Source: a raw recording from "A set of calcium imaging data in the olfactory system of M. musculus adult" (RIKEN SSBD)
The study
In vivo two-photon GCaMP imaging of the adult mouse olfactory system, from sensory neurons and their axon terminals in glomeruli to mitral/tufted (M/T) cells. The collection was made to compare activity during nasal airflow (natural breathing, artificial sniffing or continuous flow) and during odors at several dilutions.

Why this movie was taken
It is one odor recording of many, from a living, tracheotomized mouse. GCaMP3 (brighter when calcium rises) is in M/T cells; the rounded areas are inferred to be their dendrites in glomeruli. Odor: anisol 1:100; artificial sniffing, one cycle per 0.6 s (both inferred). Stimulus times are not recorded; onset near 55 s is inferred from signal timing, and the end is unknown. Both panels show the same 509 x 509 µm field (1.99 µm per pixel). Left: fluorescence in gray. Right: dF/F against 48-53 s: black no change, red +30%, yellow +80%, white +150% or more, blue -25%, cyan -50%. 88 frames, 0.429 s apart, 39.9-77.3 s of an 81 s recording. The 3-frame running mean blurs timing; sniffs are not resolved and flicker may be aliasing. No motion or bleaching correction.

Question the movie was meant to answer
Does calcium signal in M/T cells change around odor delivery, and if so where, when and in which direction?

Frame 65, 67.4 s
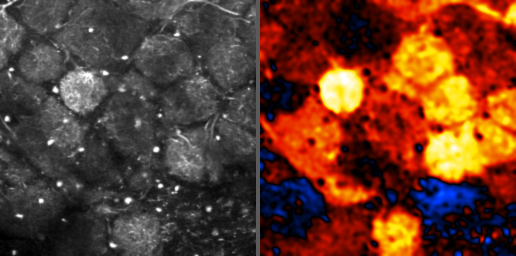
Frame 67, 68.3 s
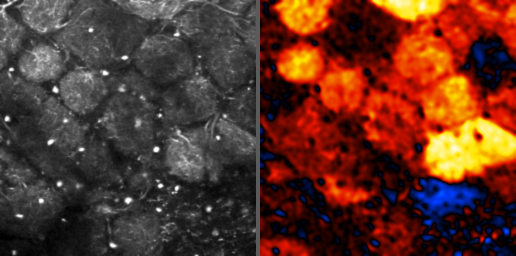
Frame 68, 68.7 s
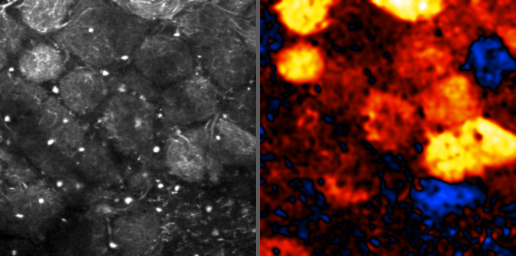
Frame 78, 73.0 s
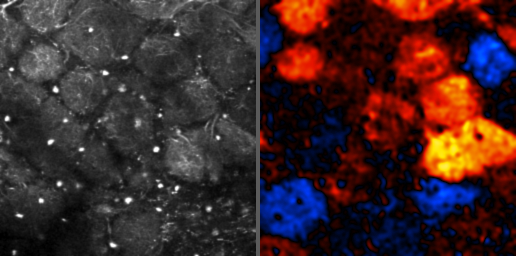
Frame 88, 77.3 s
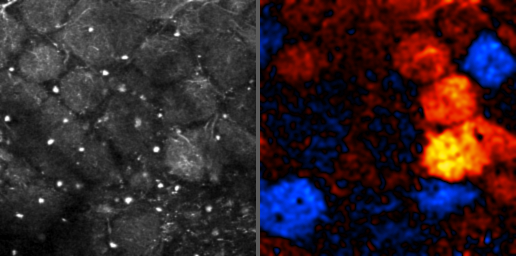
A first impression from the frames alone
Several glomeruli rise as most odor-excited glomeruli collapse. Seen: between 67.4 and 68.7 s these glomeruli climb to about 75-100% over reference while the left-of-center, large left and bottom-edge responders fall almost to reference. The rises then wane over 4-9 s, and the round upper-left glomerulus rebounds near 71.3 s. Inference: the synchrony suggests odor offset, with rebound firing or release from odor-evoked inhibition, and the slow decline suggests continued firing rather than GCaMP3 decay alone. Off responses in M/T cells are known, so the value lies in the clear glomerular segregation. The end of the stimulus is unrecorded.

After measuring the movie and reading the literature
Some glomeruli switch on when the odor ends
In one patch of mouse olfactory bulb, about 12 seconds after an odor response begins, 10 of 21 measured regions dim while four brighten strongly and then fade over several seconds, in the same way in all three repeats, most likely because the odor has just stopped.

The stimulus record is missing, and no blank, changed-duration, dilution or sensory-terminal movie was available. The cause and mechanism below are therefore inferred, from one field and one odor.

What is seen is clear. About 12 s after the odor response begins, 10 of 21 measured regions fall and 4 rise strongly, in 3 of 3 trials; one more rises weakly and six do not change consistently. The strong risers are a top-edge glomerulus, a round upper-left glomerulus, its upper neighbour and a right-edge region. In the main movie they go from 59, 18, 8 and 101% to 161, 102, 126 and 177% over reference. The rises keep 11.6-12.3 s from odor-response onset in 12 of 12 region-trials. In the main movie they halve over 2-4.6 s, while falling regions lose most of their change in about 1 s, near the limit set by the 3-frame average.

Processing does not explain it. Drift is at most 0.4 pixel, no frames repeat, and little is saturated. Adjacent whole glomeruli change in opposite directions, and step maps correlate 0.92-0.96 between trials while baseline maps do not. Averaging limits timing to about a frame but cannot create a rise.

The risers differ. The upper neighbour is nearly pure OFF: its small signal during odor is close to that of a non-responding region. The round one has a brief ON transient, a low plateau and a second rise. The two edge regions respond during odor and more at the switch.

Odor offset is the best reading (about 0.9). Continued activity is likely, because neighbouring regions show the indicator can fall faster. Release from inhibition is only a leading guess (about 0.5). Against it, none of the four risers went below baseline during odor in any trial, and the region suppressed during odor did not rebound; dim resting fluorescence might hide inhibition. Falling concentration acting on sensitive glomeruli (about 0.25), sensory-neuron rebound, or a valve or airflow step remain open. Changed sniffing is unlikely if sniffing was artificial, as the record infers.

This is known in kind. PMC13066794 shows separate ON and OFF glomerular M/T sets in awake mice, with long post-odor activity. PMC3578271 shows OFF juxtaglomerular cells tracking odor duration, and PMC6397952 M/T cells responding to concentration decrements. Left as new is repetition under artificial sniffing, which argues against the sniff-burst explanation in PMC3610170. ON and OFF patterns were not inverted here (region correlation 0.02-0.14 at 69-70 s; block maps gave 0.50-0.64), but one field cannot contest the published population result. The source paper was not found, so its Fig. S4 may already plot this.

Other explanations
1. Falling concentration: sensitive glomeruli blocked or adapted at 1:100 become active as odor washes out. For: slow decay, ON transient of the round glomerulus, two right-hand responders active over 9 s after the switch, no below-baseline dip in the risers. Against: upper neighbour has no transient on the rising phase. About 0.25; untested, needs a dilution series.
2. Sensory-neuron rebound relayed to M/T cells. About 0.15; untested, needs terminal imaging of this field.
3. Airflow, valve or pressure step, or contaminated clean line. Cannot be excluded without a blank; the upper neighbour does not respond at onset, when a similar step would be expected. About 0.1.
4. Changed sniffing at offset (warned of for awake mice in PMC3610170). Unlikely if, as the record infers, the mouse is tracheotomized with artificial sniffing. Below 0.05.
5. Motion, focus, display or averaging artefact. Opposite-signed whole glomeruli, drift at most 0.4 px and 3 of 3 repeats argue against it. The 3-frame mean can blur about one frame and so cannot prove exact simultaneity, but it cannot create rises. Reference scaling cannot either, since the gray panel shows them. Below 0.01.
6. GCaMP3 decay only: cannot make the rises.

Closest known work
Nearest: PMC13066794 (opened). Awake Thy1-GCaMP6f mice, M/T dendrites in glomeruli, 5 s odors: distinct ON and OFF glomerular sets, post-odor suppression, rebound, long-lasting OFF activity, release from inhibition proposed. Same compartment and phenomenon. Left as new here: anisol, about 12 s, artificial sniffing in a tracheotomized mouse (inferred), and no ON-OFF inversion across 21 regions, though one field and one odor cannot contradict their population result.
PMC3578271 (opened): OFF juxtaglomerular neurons whose latency follows odor duration; different cells, and it does the duration test missing here.
PMC6397952 (opened): M/T cells responding to concentration decrements; electrophysiology.
PMC3610170 (opened): M/T GCaMP2; sniff bursts can produce apparent offset responses.
PMC8059884 (opened): glutamate onto M/T dendrites, slow returns after offset; no OFF excitation in the passages read.
PMC7335155 (opened): mixture antagonism in sensory neurons; passages read contain no offset rebound.
PMC11908152, PMC4585128, PMC6597857 (opened): no match for offset or rebound terms.

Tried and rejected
Went against the reader or against me:
- Below-baseline inhibition before the rise: 0 of 4 risers in any trial.
- Rebound of the region suppressed during odor (BRblue): none.
- My earlier claim of a positive ON-OFF relation (0.50-0.64 by blocks) does not hold by region: 0.02-0.14 at 69-70 s, 0.18-0.42 later. I keep only 'no inversion seen'.
- 71.3 s rebound of the round glomerulus: weak outside the main movie.
- 'Most excited glomeruli collapse': 10 of 21 fall, but two bright responders fall only partly.
- Exponential fits: several hit the offset limit.
Rejected: motion, focus, duplicates, saturation; indicator decay as cause of the rises; neuropil bleed as cause of the rises (a check map).

